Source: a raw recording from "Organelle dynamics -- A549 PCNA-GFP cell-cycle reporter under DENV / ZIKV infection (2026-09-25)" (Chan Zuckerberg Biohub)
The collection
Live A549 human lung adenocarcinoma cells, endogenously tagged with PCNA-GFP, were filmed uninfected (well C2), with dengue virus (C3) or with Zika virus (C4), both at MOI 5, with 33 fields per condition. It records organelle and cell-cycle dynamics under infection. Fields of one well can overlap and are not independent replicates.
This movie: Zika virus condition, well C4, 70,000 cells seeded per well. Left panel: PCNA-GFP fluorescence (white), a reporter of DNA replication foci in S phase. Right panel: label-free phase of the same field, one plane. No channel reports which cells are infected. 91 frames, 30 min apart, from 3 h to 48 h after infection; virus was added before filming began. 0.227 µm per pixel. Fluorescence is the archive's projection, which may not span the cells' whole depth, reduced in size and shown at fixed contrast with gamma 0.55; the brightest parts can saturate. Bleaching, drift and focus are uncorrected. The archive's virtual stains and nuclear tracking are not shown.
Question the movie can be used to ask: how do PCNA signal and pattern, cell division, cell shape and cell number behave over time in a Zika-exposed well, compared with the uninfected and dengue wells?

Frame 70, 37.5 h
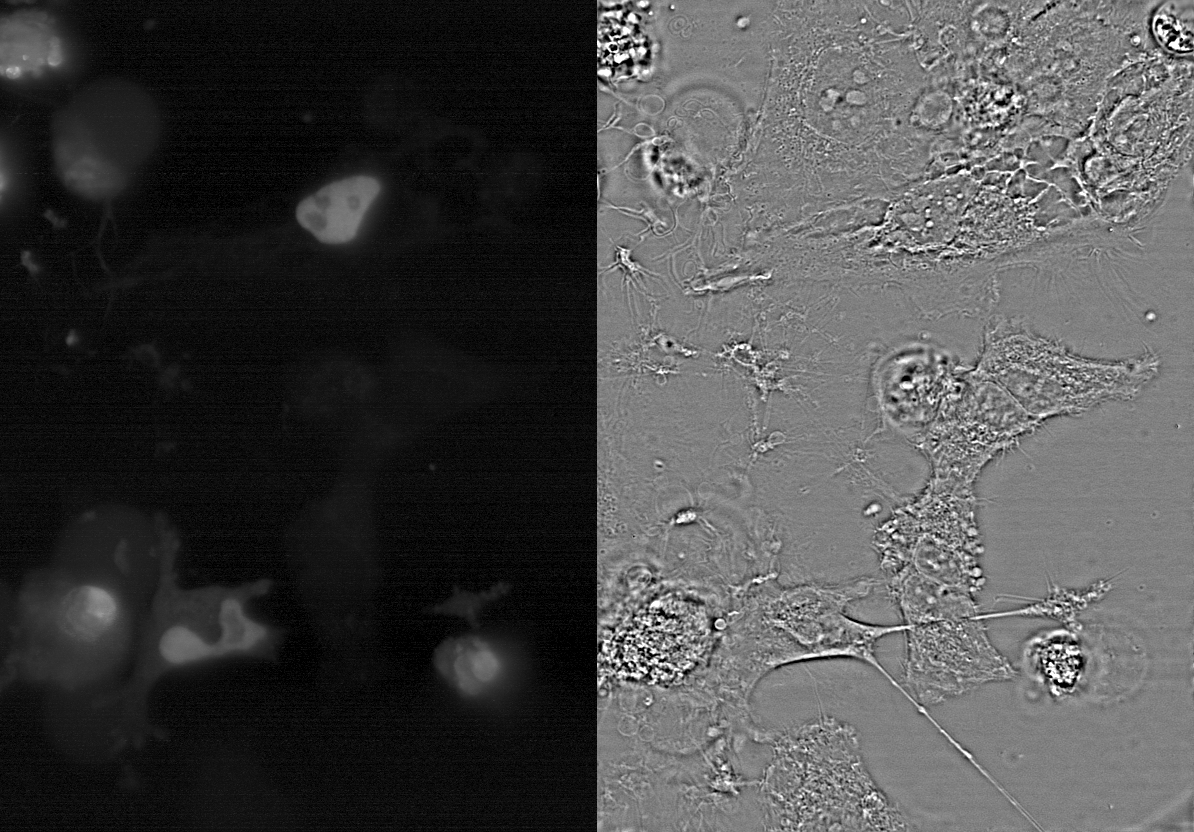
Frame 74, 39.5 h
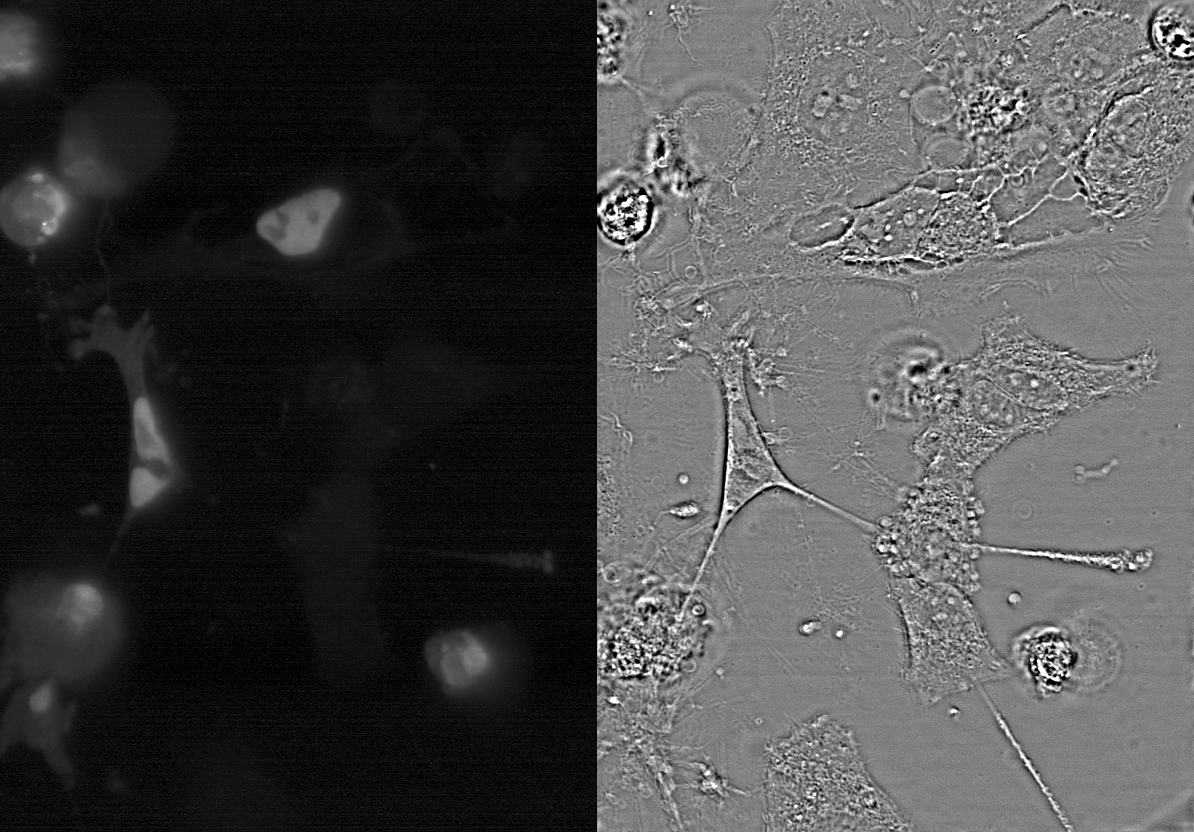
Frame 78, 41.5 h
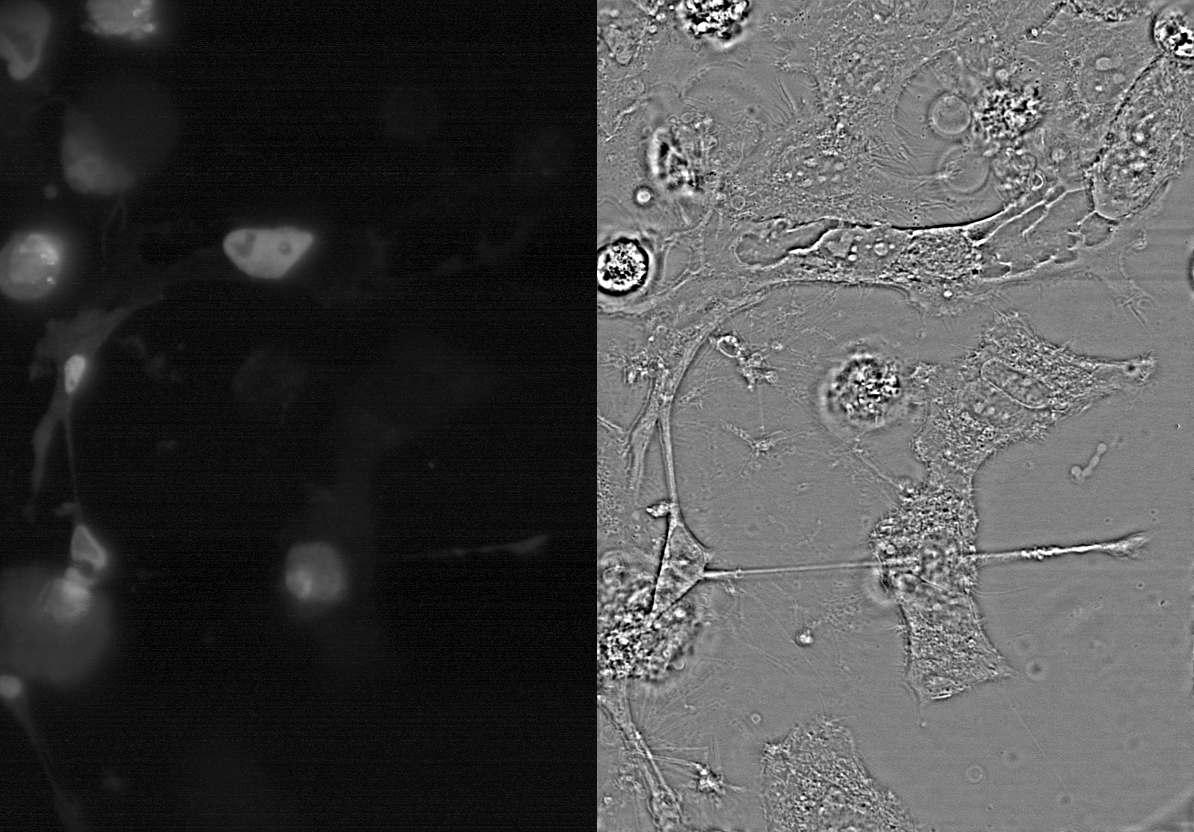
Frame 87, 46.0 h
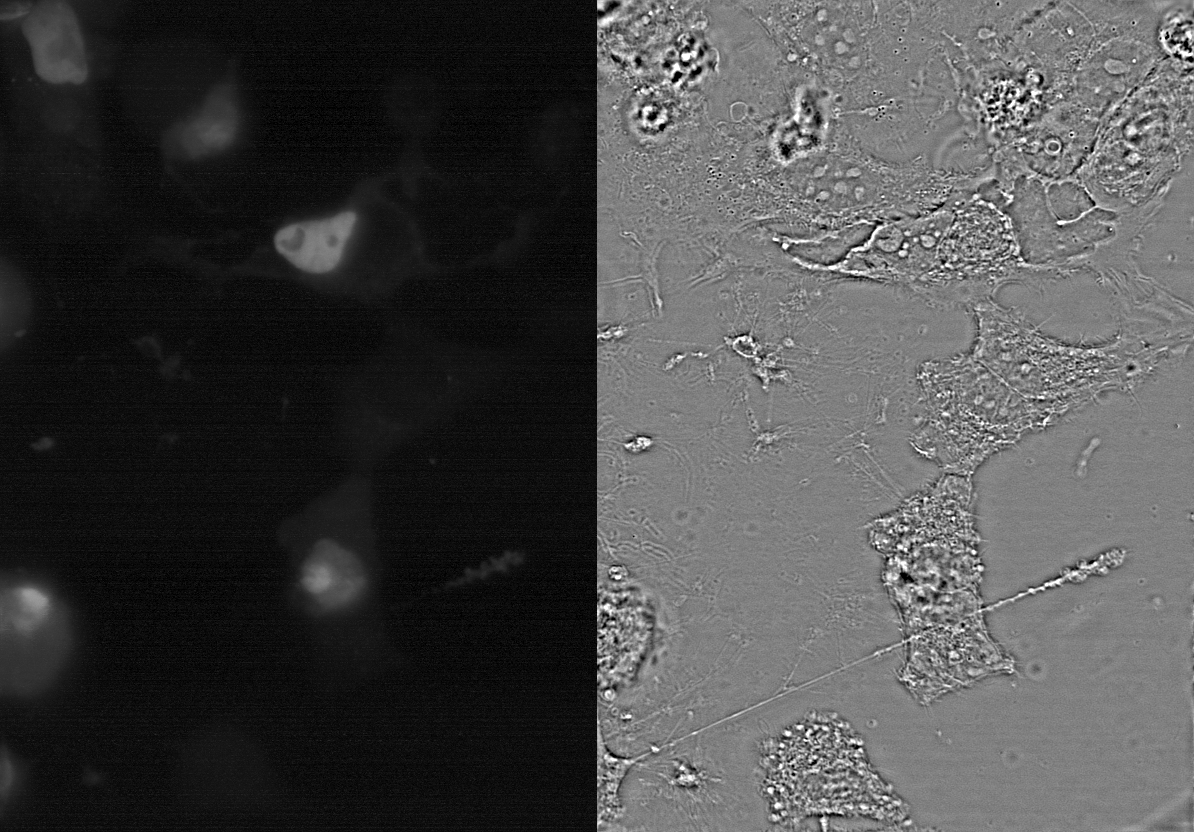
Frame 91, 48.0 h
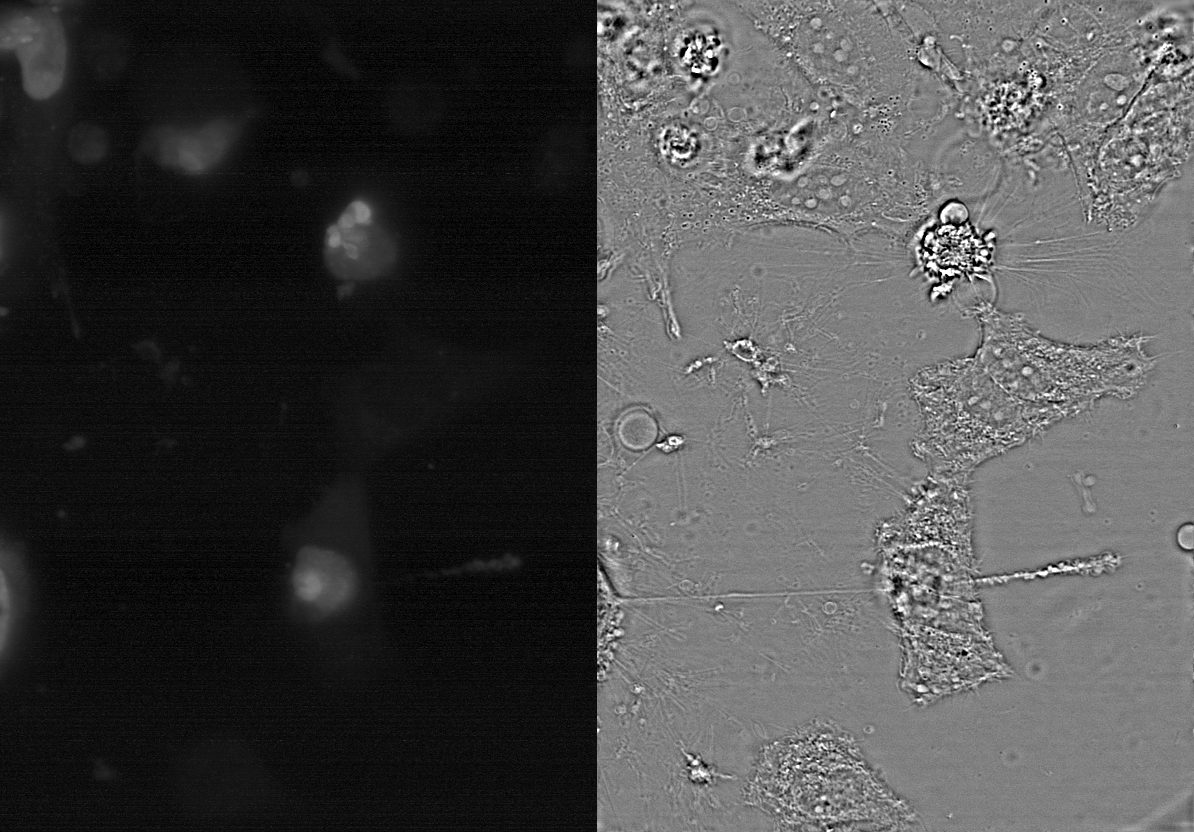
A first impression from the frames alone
A migrating interphase cell pulls its nucleus into pieces and separates into two nucleated bodies without visible mitosis. Seen: the nucleus is drawn into a spike and then a dumbbell, and a small PCNA-bright piece is left in another lamella. The remaining lobes separate on a thin strand, rejoin at 42.5 h and separate again. The bodies move apart on a tether that is gone by 46 h. PCNA never disperses as it does at the 7.5-8 h mitosis. Known: opposing protrusions can split multinucleate or polyploid cells (cytofission), and migration can deform and rupture nuclei. Inference: traction divides one already lobed nucleus. PCNA staying nuclear in every piece implies that any rupture was small or quickly resealed. Two entangled cells, or a cell that was already binucleate, remain possible.

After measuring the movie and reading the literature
Migrating cell's lobed nucleus parts into pieces
In one crawling cell in a Zika-exposed dish, an already lobed nucleus was drawn into a spike and then into separate-looking bodies while the cell stretched, with no visible mitosis, and some bodies later came back together in new groupings.

What is missing comes first. No DNA, lamin, membrane or infection marker exists here, so nuclear severing, cell division, traction and any role of Zika are untested. This is one cell in one movie, and 0 of 5 other movies show it.

A nucleus normally divides only through mitosis. In this field one crawling A549 cell appears to part its nucleus by being stretched. It enters at about 28 h with a horseshoe-shaped nucleus. From 36.5 to 37.5 h its lobes are joined by PCNA signal at 0.7-0.9 of the weaker lobe, well above cytoplasm. It then spreads in opposite directions beside a dead giant cell. At 39 h one lobe is drawn into a spike about 30 um long. Half an hour later a compact bright piece sits about 54 um away. By 41 h a larger body has left upward, with no PCNA bridge detectable except the thin cell strand. At 42.5 h the lobes touch again; by 43.5 h they part once more.

The lobes regroup. The upper body holds about 30% of segmented PCNA after its first separation and 56-68% after the next, at two thresholds, and its own signal rises from about 170 to 270-306. The small first piece returns against the lower body at 44 h. Changing partners argues against two entangled cells. The cell never rounds and PCNA never disperses, unlike real mitoses.

Some measurements go the other way. The PCNA sum is flat from 39.5 to 42.5 h (556-613) but falls to 431 at 44 h, so the share is only approximate. It also rose unexplained before the first split. Gaps between lobes at 38 and 39.5 h would fit a cell that already had several nuclei, and lobed nuclei occur in both uninfected fields. Strand segments remain at 45.5 h, and both bodies leave the frame by 46 h.

Projection could not create bodies 44-74 um apart that match the phase outline. It could make overlapping nuclei look joined beforehand, make touching pieces look fused at 42.5 and 44 h, and hide a thin thread between pieces. Half-hour sampling hides the moment of parting. Both keep rival 1 alive.

The record has no paper. The nearest paper opened is traction-driven cytofission of post-mitotic daughters. What is left as new is an interphase lobed nucleus drawn out, parted and regrouped, seen once. Key literature on migration-induced nuclear rupture was not readable.

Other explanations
1) A cell already multinucleate or micronucleated, or with lobes joined only by overlap in projection, whose nuclei were carried apart without tearing (about 28%). For: internal gaps at 38 and 39.5 h; the middle lobe later moves as a unit; lobed nuclei follow mitosis in Zika field 0247 and occur in controls. Against: strong bridge at 36.5-37.5 h, and the first piece arose from a tapering spike.
2) Dying-cell nuclear breakup (about 5%). For: many neighbours die; the lower body dims. Against: lamellae stay active and pieces smooth while in view.
3) Two entangled cells (about 5%). Against: one outline and one nuclear complex followed from 34.5 to 37.5 h; lobes change partner.
4) Missed mitosis (about 1%). Against: no rounding or PCNA dispersal, with repeated regrouping.
5) Drift or display artefact for the separations themselves (about 1%). Against: matching phase outline; shifts small.
Within the best explanation, severed pieces and lobes still joined by an undetected thread cannot be told apart.

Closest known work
Nearest opened: PMC6702736 (passages read). Fibroblast daughters joined by a septin-stabilised bridge are parted by traction ('cytofission') on re-adhesion. Same: non-mitotic pulling apart on a tether. Differs: products of one interrupted mitosis. Left as new: lobes of an interphase nuclear complex drawn out as a spike, separated and regrouped, in one cell.
PMC3206950 (passages read): interphase nuclear budding with blebs, on a chromatin stalk. Same: a nuclear piece leaves in interphase. Differs: small lamin-B1-negative buds, not a long spike or large lobes.
PMC12863304 (passages read): paclitaxel deforms interphase nuclei through SUN2 and lamin A/C. Its multimicronuclei always followed division, which favours rival 1.
PMC9865596 (passages read): irradiated giant cells yield small mononuclear cells ('neosis'). Differs: no such kinematics.
PMC13288479 (passages read): Zika in A549, aggresomes and microtubule change; no nuclear splitting in the passages read.
PMC12583611 (abstract only): envelope rupture in confined migration; here open ground.
PMC2645504 (abstract only): cytofission model.
PMC4833568 (Denais 2016): not available.

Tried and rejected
Rejected: a Zika effect (one cell, no infection marker, 0 of 5 other movies, lobed nuclei in 2 of 2 uninfected fields). Rejected: completed separation into two cells (tethered, rejoined, left the field). Rejected: reading the rise in total PCNA before the split. Weakened: PCNA conservation, which holds for frames 74-80 but not at frame 83. Discarded bottlenecks at frames 60, 64, 72 and 73, where a peak fell on a neighbour, the same lobe, or off the spike tip; frame 73 was re-measured along the ridge. Sums at frames 78, 79, 81, 84 and 85 were not used: regions touched the dead cell, were incompletely boxed, or were cut by the edge or threshold.

